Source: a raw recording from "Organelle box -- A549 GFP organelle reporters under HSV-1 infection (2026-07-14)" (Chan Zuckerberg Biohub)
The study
Live A549 human lung adenocarcinoma cells, each well carrying one GFP-tagged organelle marker, are left uninfected or infected with mCherry-tagged herpes simplex virus 1 (HSV-1) at MOI 3 and imaged on a spinning-disk confocal every 3 h.

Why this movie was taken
It is one of 18 uninfected control fields for this marker (wells A4, B4), to compare with 32 infected fields (wells C4, D4); it was not chosen for what it shows. This field is in well B4. Top left: GFP-tagged MAP1LC3B, a marker for autophagosomes, as a maximum projection that may not span the cells' whole depth. Top right: label-free phase, one plane. Bottom left: the virus's mCherry channel, one plane; no virus was added here. Bottom right: Hoechst (DNA), one plane. 7 frames, at 0, 3, 6, 9, 12, 15 and 18 h after virus was added to the infected wells; 0.351 µm per pixel. Cells can move, divide or detach unseen between frames. Fluorescence is shown with gamma 0.7 and fixed contrast; the brightest parts can saturate. Bleaching, drift and focus are not corrected. Fields of one well may overlap.

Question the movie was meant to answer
Without virus, how do the MAP1LC3B signal, the cells and their nuclei look over 18 h, and does anything change?

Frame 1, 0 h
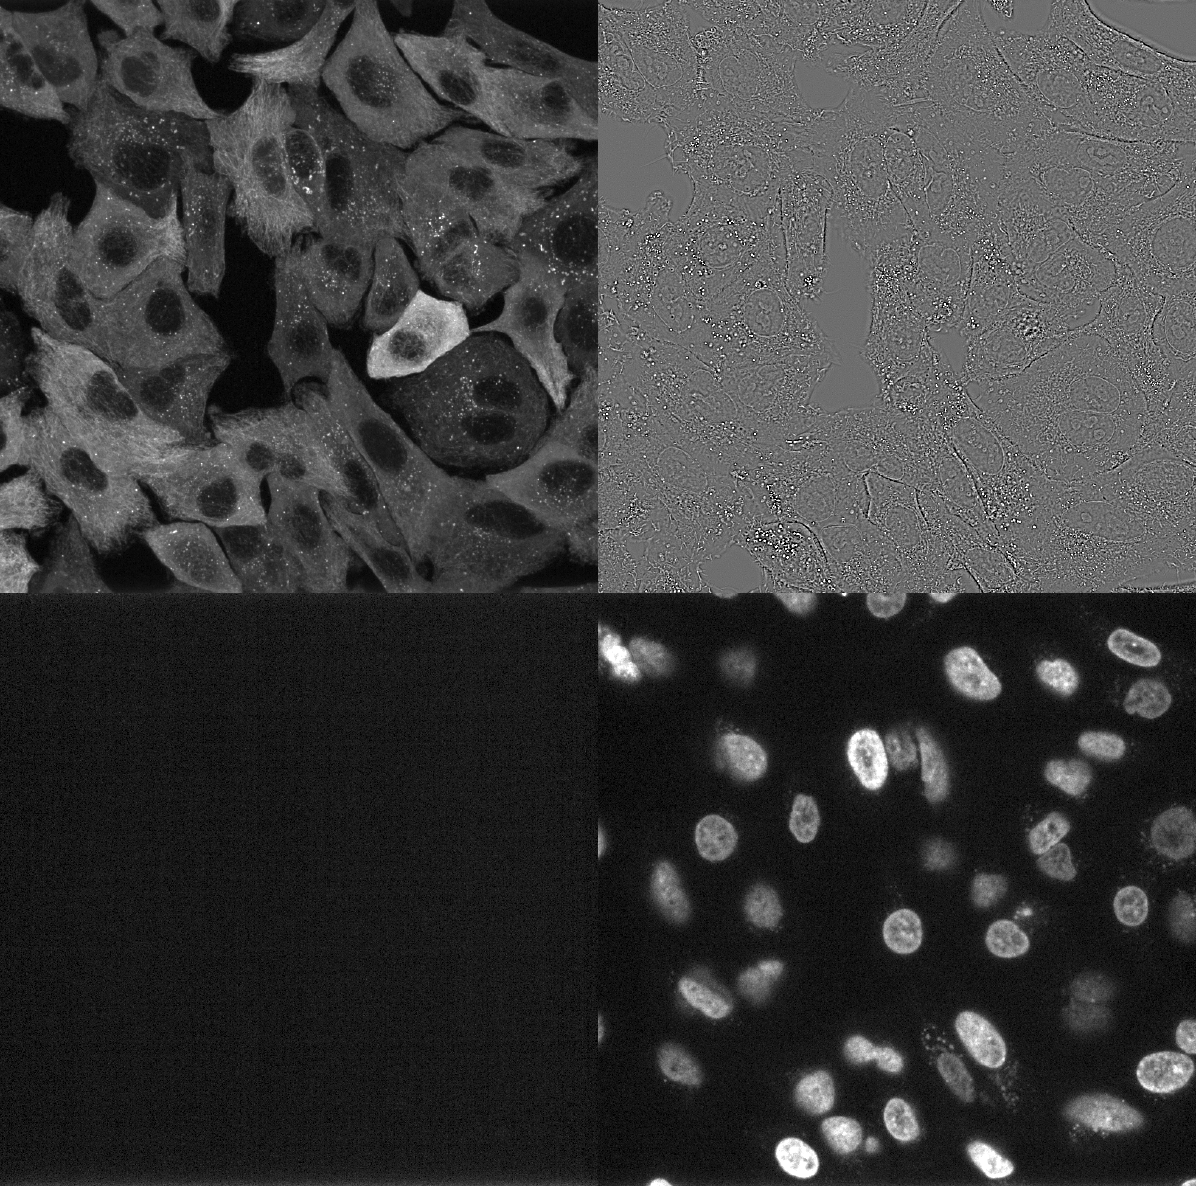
These uninfected A549 cells, an adherent lung epithelial tumour line, carry GFP-tagged LC3B as a readout of autophagy. LC3B is known to exist as a soluble cytosolic pool and a lipid-conjugated form on autophagosome membranes, which fuse with lysosomes to recycle their contents. Puncta therefore mark mostly autophagosomes, but their number reflects formation minus clearance, not flux. The control asks how this balance drifts without HSV-1, which is known to suppress autophagy through ICP34.5 and, perhaps mainly in non-neuronal cells, through Us3 (PMC9655901).

At 0 h autophagy looks basal and uneven. Most cells hold LC3B mainly as a diffuse cytoplasmic pool that is weaker in the nucleus, with scattered puncta. Some have many more, including a large, dim cell with two nuclei and a few whose puncta cluster beside the nucleus, where autophagosomes commonly gather to meet lysosomes. Fibrous texture in several spread cells probably reflects LC3B along microtubules, its original binding partner. One compact cell is far brighter yet largely diffuse, suggesting higher expression rather than more autophagy.

The cells form a nearly continuous sheet with open gaps. Nearly all nuclei are in interphase, some lobed or paired; Hoechst specks around a few are perhaps dye in lysosomes or mitochondrial DNA. In the brightest cell they adjoin a compact granular cluster seen in phase, within the cell's outline. The mCherry channel shows only background, as expected without virus.

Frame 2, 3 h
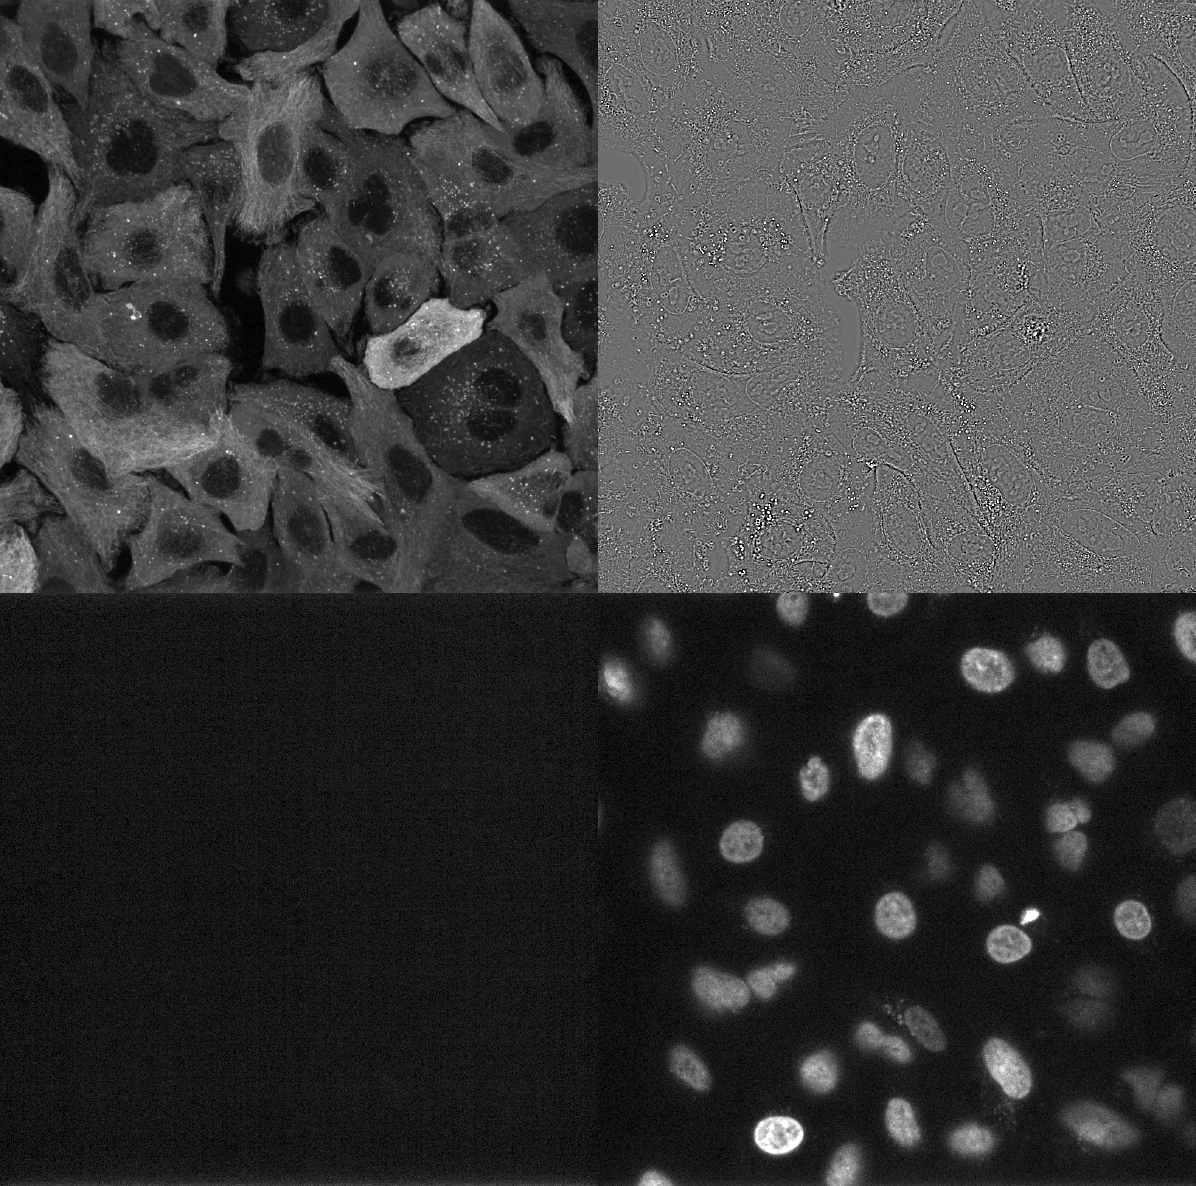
Autophagosomes are being redistributed and probably turned over within individual cells while LC3B across the sheet stays near basal. In the densely punctate cell beside the highly expressing one, the bright cluster has loosened into dimmer puncta spread around the nucleus; their number has not fallen, so dispersal explains this better than clearance. The perinuclear cluster in another cell has truly thinned, by about half, whereas a cell on the other side of the central gap now holds a compact LC3B-bright clump. Clearance into lysosomes could explain the thinning, though movement between 3 h frames could as well. The large binucleate cell remains punctate, so its higher load persists.

The cells are also spreading and migrating, narrowing the central gap and largely filling others. The brightest cell has elongated but remains mostly diffuse, consistent with high expression.

The Hoechst specks beside that cell's nucleus have given way to one intense body, still at the edge of the granular cluster that phase shows within the cell's outline. The cell's own nucleus looks intact, so this is probably condensed DNA in debris the cell has engulfed or lies over, or a dye aggregate. No mitosis is evident, and mCherry remains at background.

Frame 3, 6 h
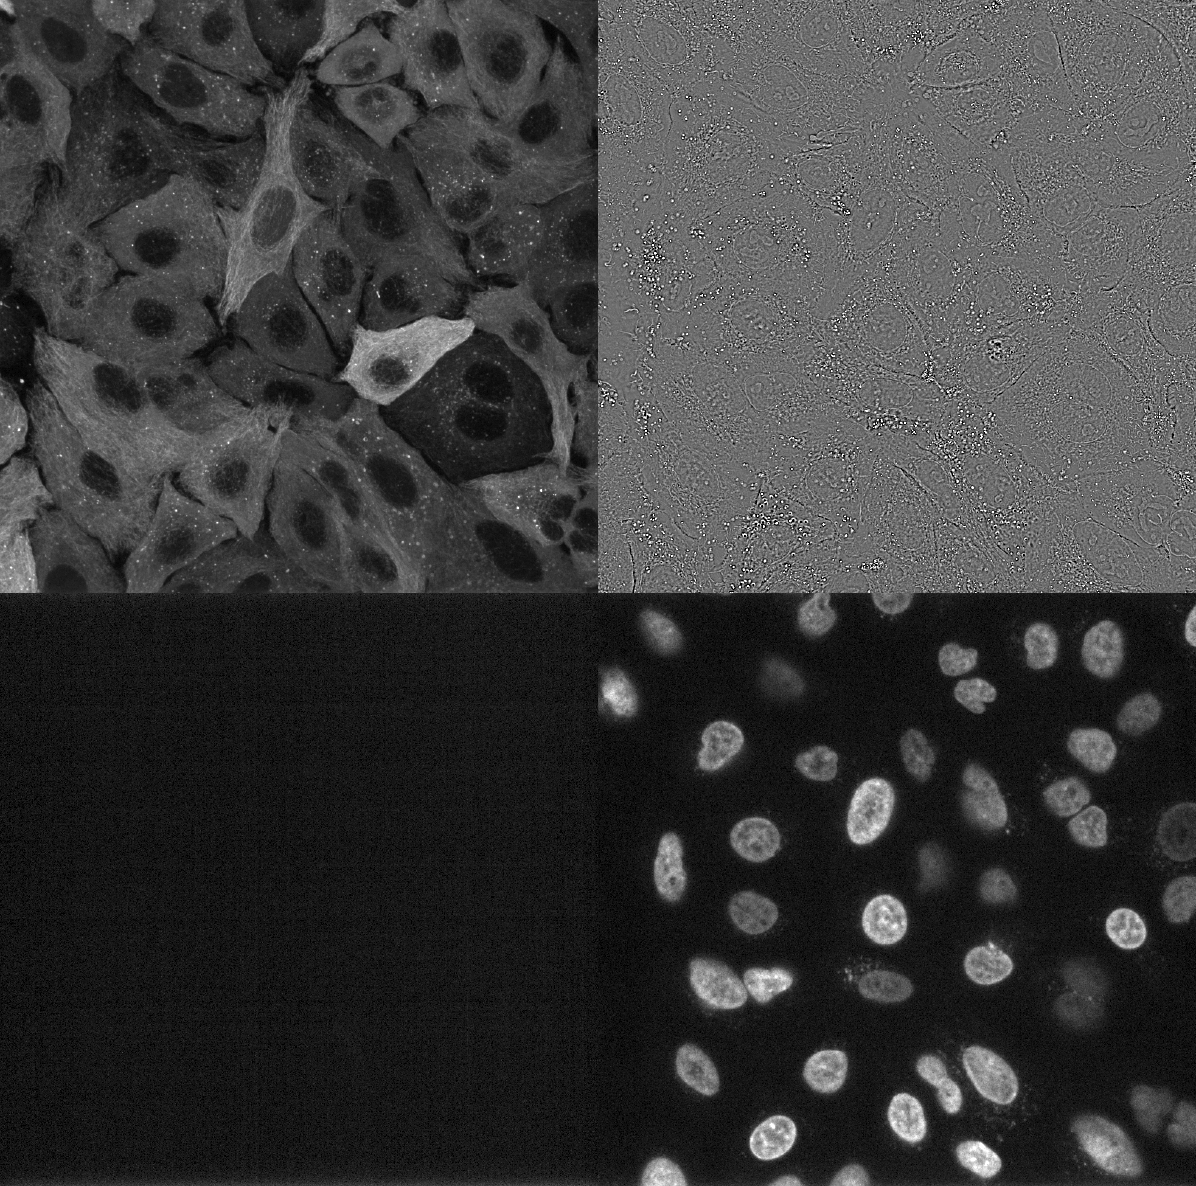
A cell has almost certainly divided between frames, so the uninfected culture is still proliferating. Near the upper edge, one broad cell with a single large oval nucleus has been replaced by two compact neighbours with small, indented nuclei, as expected for recent daughters still respreading. LC3B is less excluded from their nuclei than in most cells, perhaps because cytosolic LC3B mixed in when the nuclear envelope broke down.

Spreading and migration have closed the central gap. The fibrous, LC3B-rich cell has stretched into a spindle along it, and a dim cell has flattened across its lower end.

LC3B clusters remain short-lived: the clump that appeared by 3 h is gone, through clearance or dispersal. The binucleate cell still has puncta, though they are fewer and weaker, so autophagy does not appear to be building up.

The intense Hoechst body shows only as a speck beside an intact nucleus, but the granular cluster that held it is still plain in phase and has moved with the brightest cell, now over the edge of its nucleus. The body has therefore probably left the single Hoechst plane rather than been degraded, and the cell seems to carry it.

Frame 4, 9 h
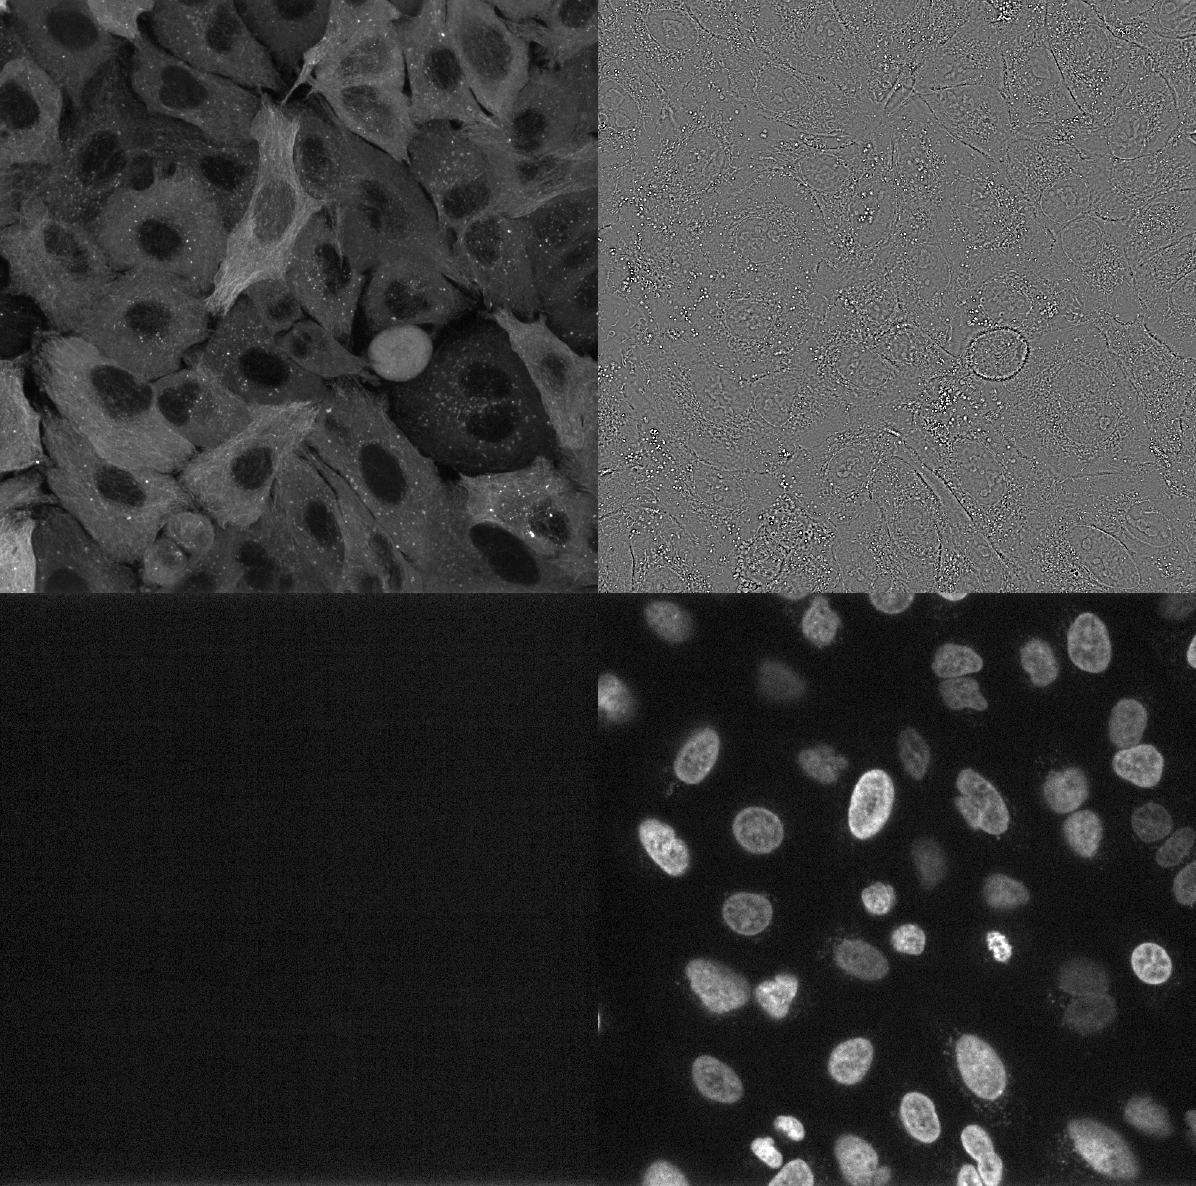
Several cells are going through mitosis, so division has picked up in the uninfected sheet. The strongest LC3B expresser has rounded up, and its Hoechst-stained DNA has condensed into a compact, irregular mass, fitting prometaphase or metaphase. LC3B now fills this cell without a dark nucleus, as expected once the nuclear envelope breaks down, which supports the mixing proposed for the earlier daughters. Its LC3B is also roughly 40% dimmer in projection than at 6 h, perhaps partly by dilution into the former nuclear space and a swollen mitotic cell. It shows almost no distinct puncta; autophagosome formation is repressed at the onset of mitosis in other cells (PMC7138195), but this cell was already mostly diffuse.

At least two other cells have divided. Near the sheet's centre, one round nucleus has been replaced by two small nuclei in separate small cells, and near the lower edge two compact nuclei lie in a rounded pair, probably just past cytokinesis. At the right edge two small dim nuclei replace one large dim one, probably a third division. The earlier daughters have flattened and their nuclei have enlarged.

Autophagy remains cell-specific. A cell near the lower right corner, already punctate at 3 and 6 h, now has brighter perinuclear clusters, whereas the binucleate cell's puncta are still about as few and weak as at 6 h. mCherry remains at background.

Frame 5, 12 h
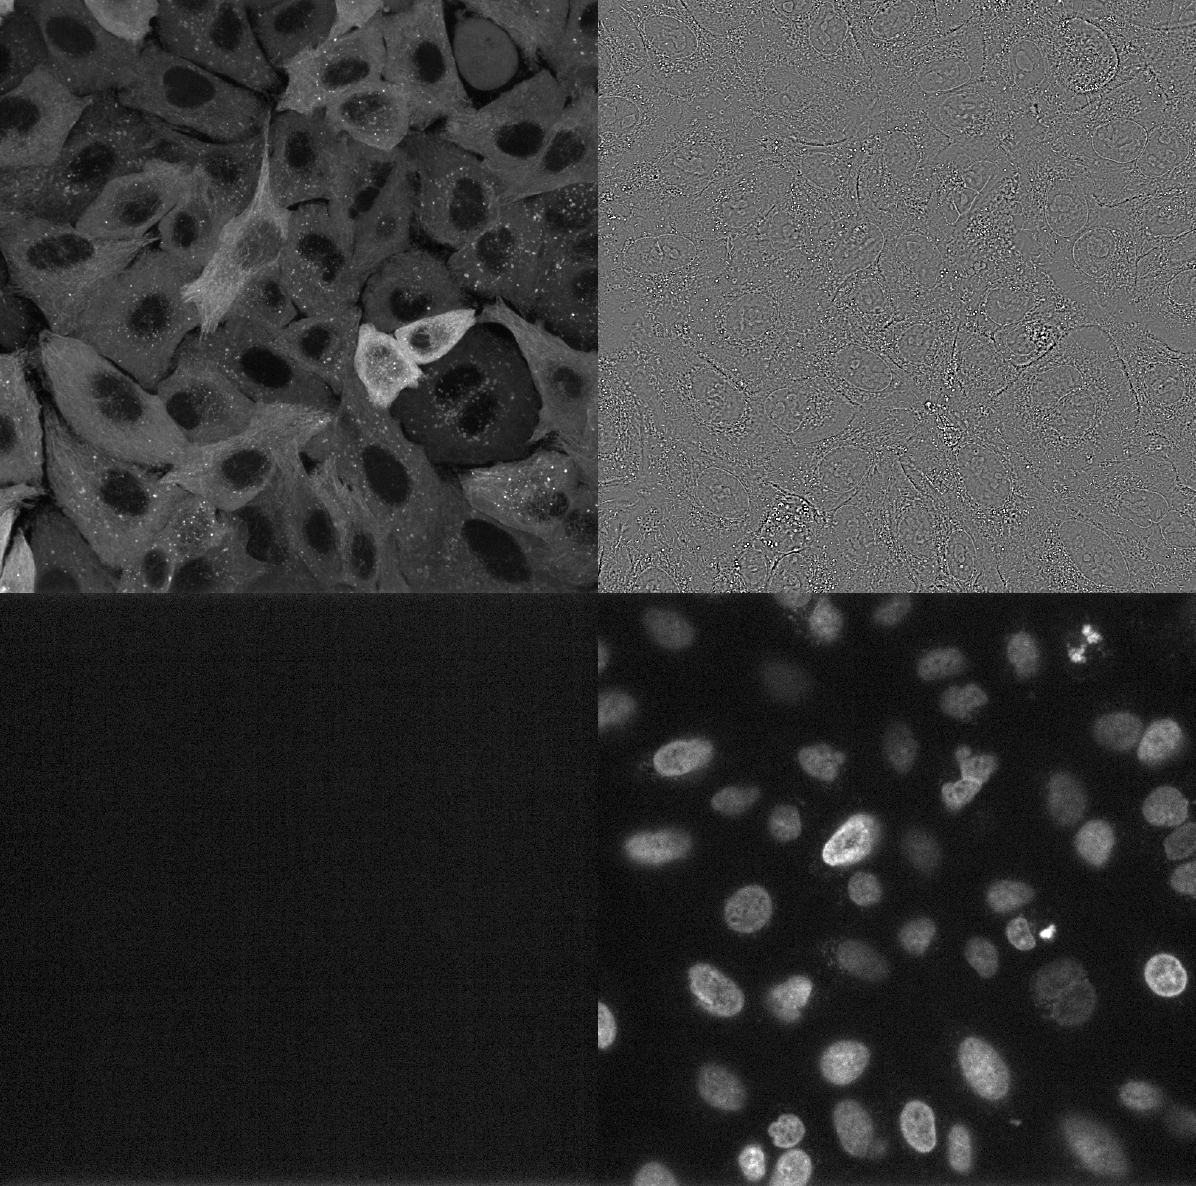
The highest LC3B expresser has completed mitosis, leaving two bright daughters on the same spot. LC3B is again lower over their re-formed nuclei and scattered puncta have returned. One daughter of the pair near the lower edge is likewise densely punctate, consistent with autophagosomes re-forming after division. With one expresser now two, bright cells need not mean induced autophagy.

Division continues. Left of the sheet's centre, two smaller nuclei have replaced one round nucleus, probably after another mitosis. Near the upper right, a cell has rounded up and its LC3B is smooth, with no dark nucleus. Its chromatin forms several separate clumps, suggesting a mitosis with poorly aligned or multipolar chromosomes, although early apoptosis is possible.

An intense Hoechst body abuts one bright daughter's nucleus, amid the same kind of compact granular cluster that the mother carried from 0 to 6 h. It is most likely the mother's body, inherited by this daughter and back in the focal plane, rather than chromatin lost during the division.

The binucleate cell remains punctate. Many nuclei look dimmer and softer, which could be focus or bleaching. mCherry stays at background.

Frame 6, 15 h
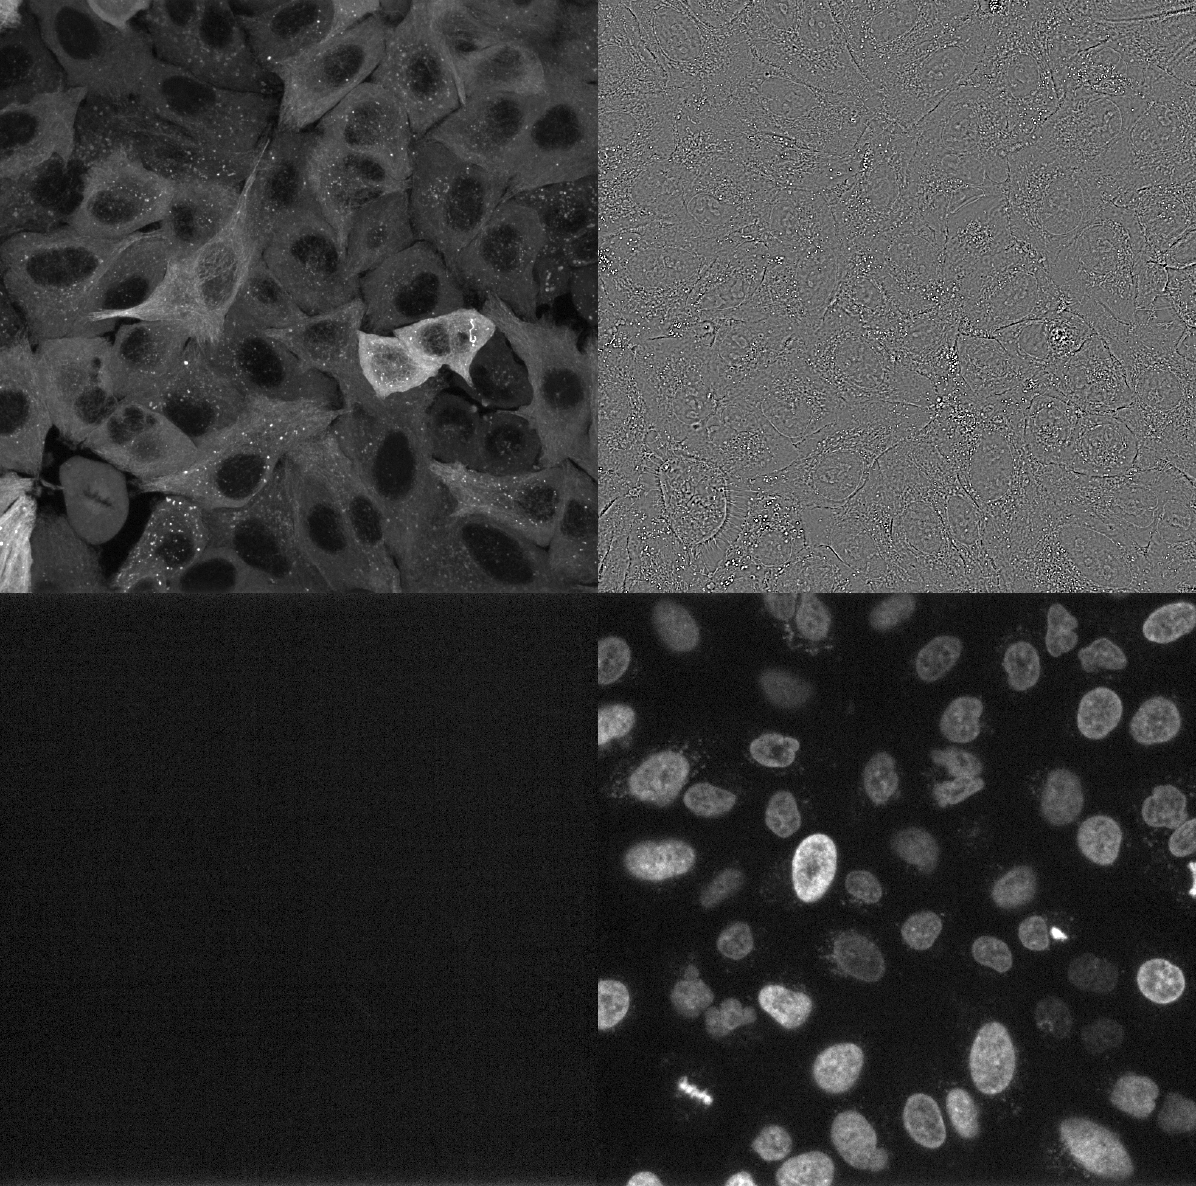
The uninfected cells keep dividing, some abnormally. The large binucleate cell is gone, and three small cells with similarly dim LC3B and Hoechst nuclei occupy its place. It probably entered mitosis with doubled centrosomes and split three ways, as filmed in other binucleate human cells (PMC5355243), though a fourth daughter could be hidden; the daughters keep only scattered puncta, about a third as many as their mother. The rounded cell near the upper right has yielded two irregular nuclei in flattened cytoplasm, which favours mitosis over apoptosis. On the left, two cells with lobed nuclei have replaced one large cell, perhaps reflecting uneven chromosome segregation.

Near the lower left, a rounded cell is in metaphase: its Hoechst plate excludes otherwise smooth LC3B. Intense chromatin cut off at the right edge is probably another mitosis. A neighbour of the metaphase cell is rich in bright puncta, so autophagosome load still varies by cell.

One bright daughter now shows the Hoechst body in an LC3B-poor hollow beside a curved LC3B-bright structure, suggesting engulfed debris, possibly with LC3B recruited to its membrane.

Nuclei are sharper again, so the 12 h softening was mainly focus. mCherry stays at background.

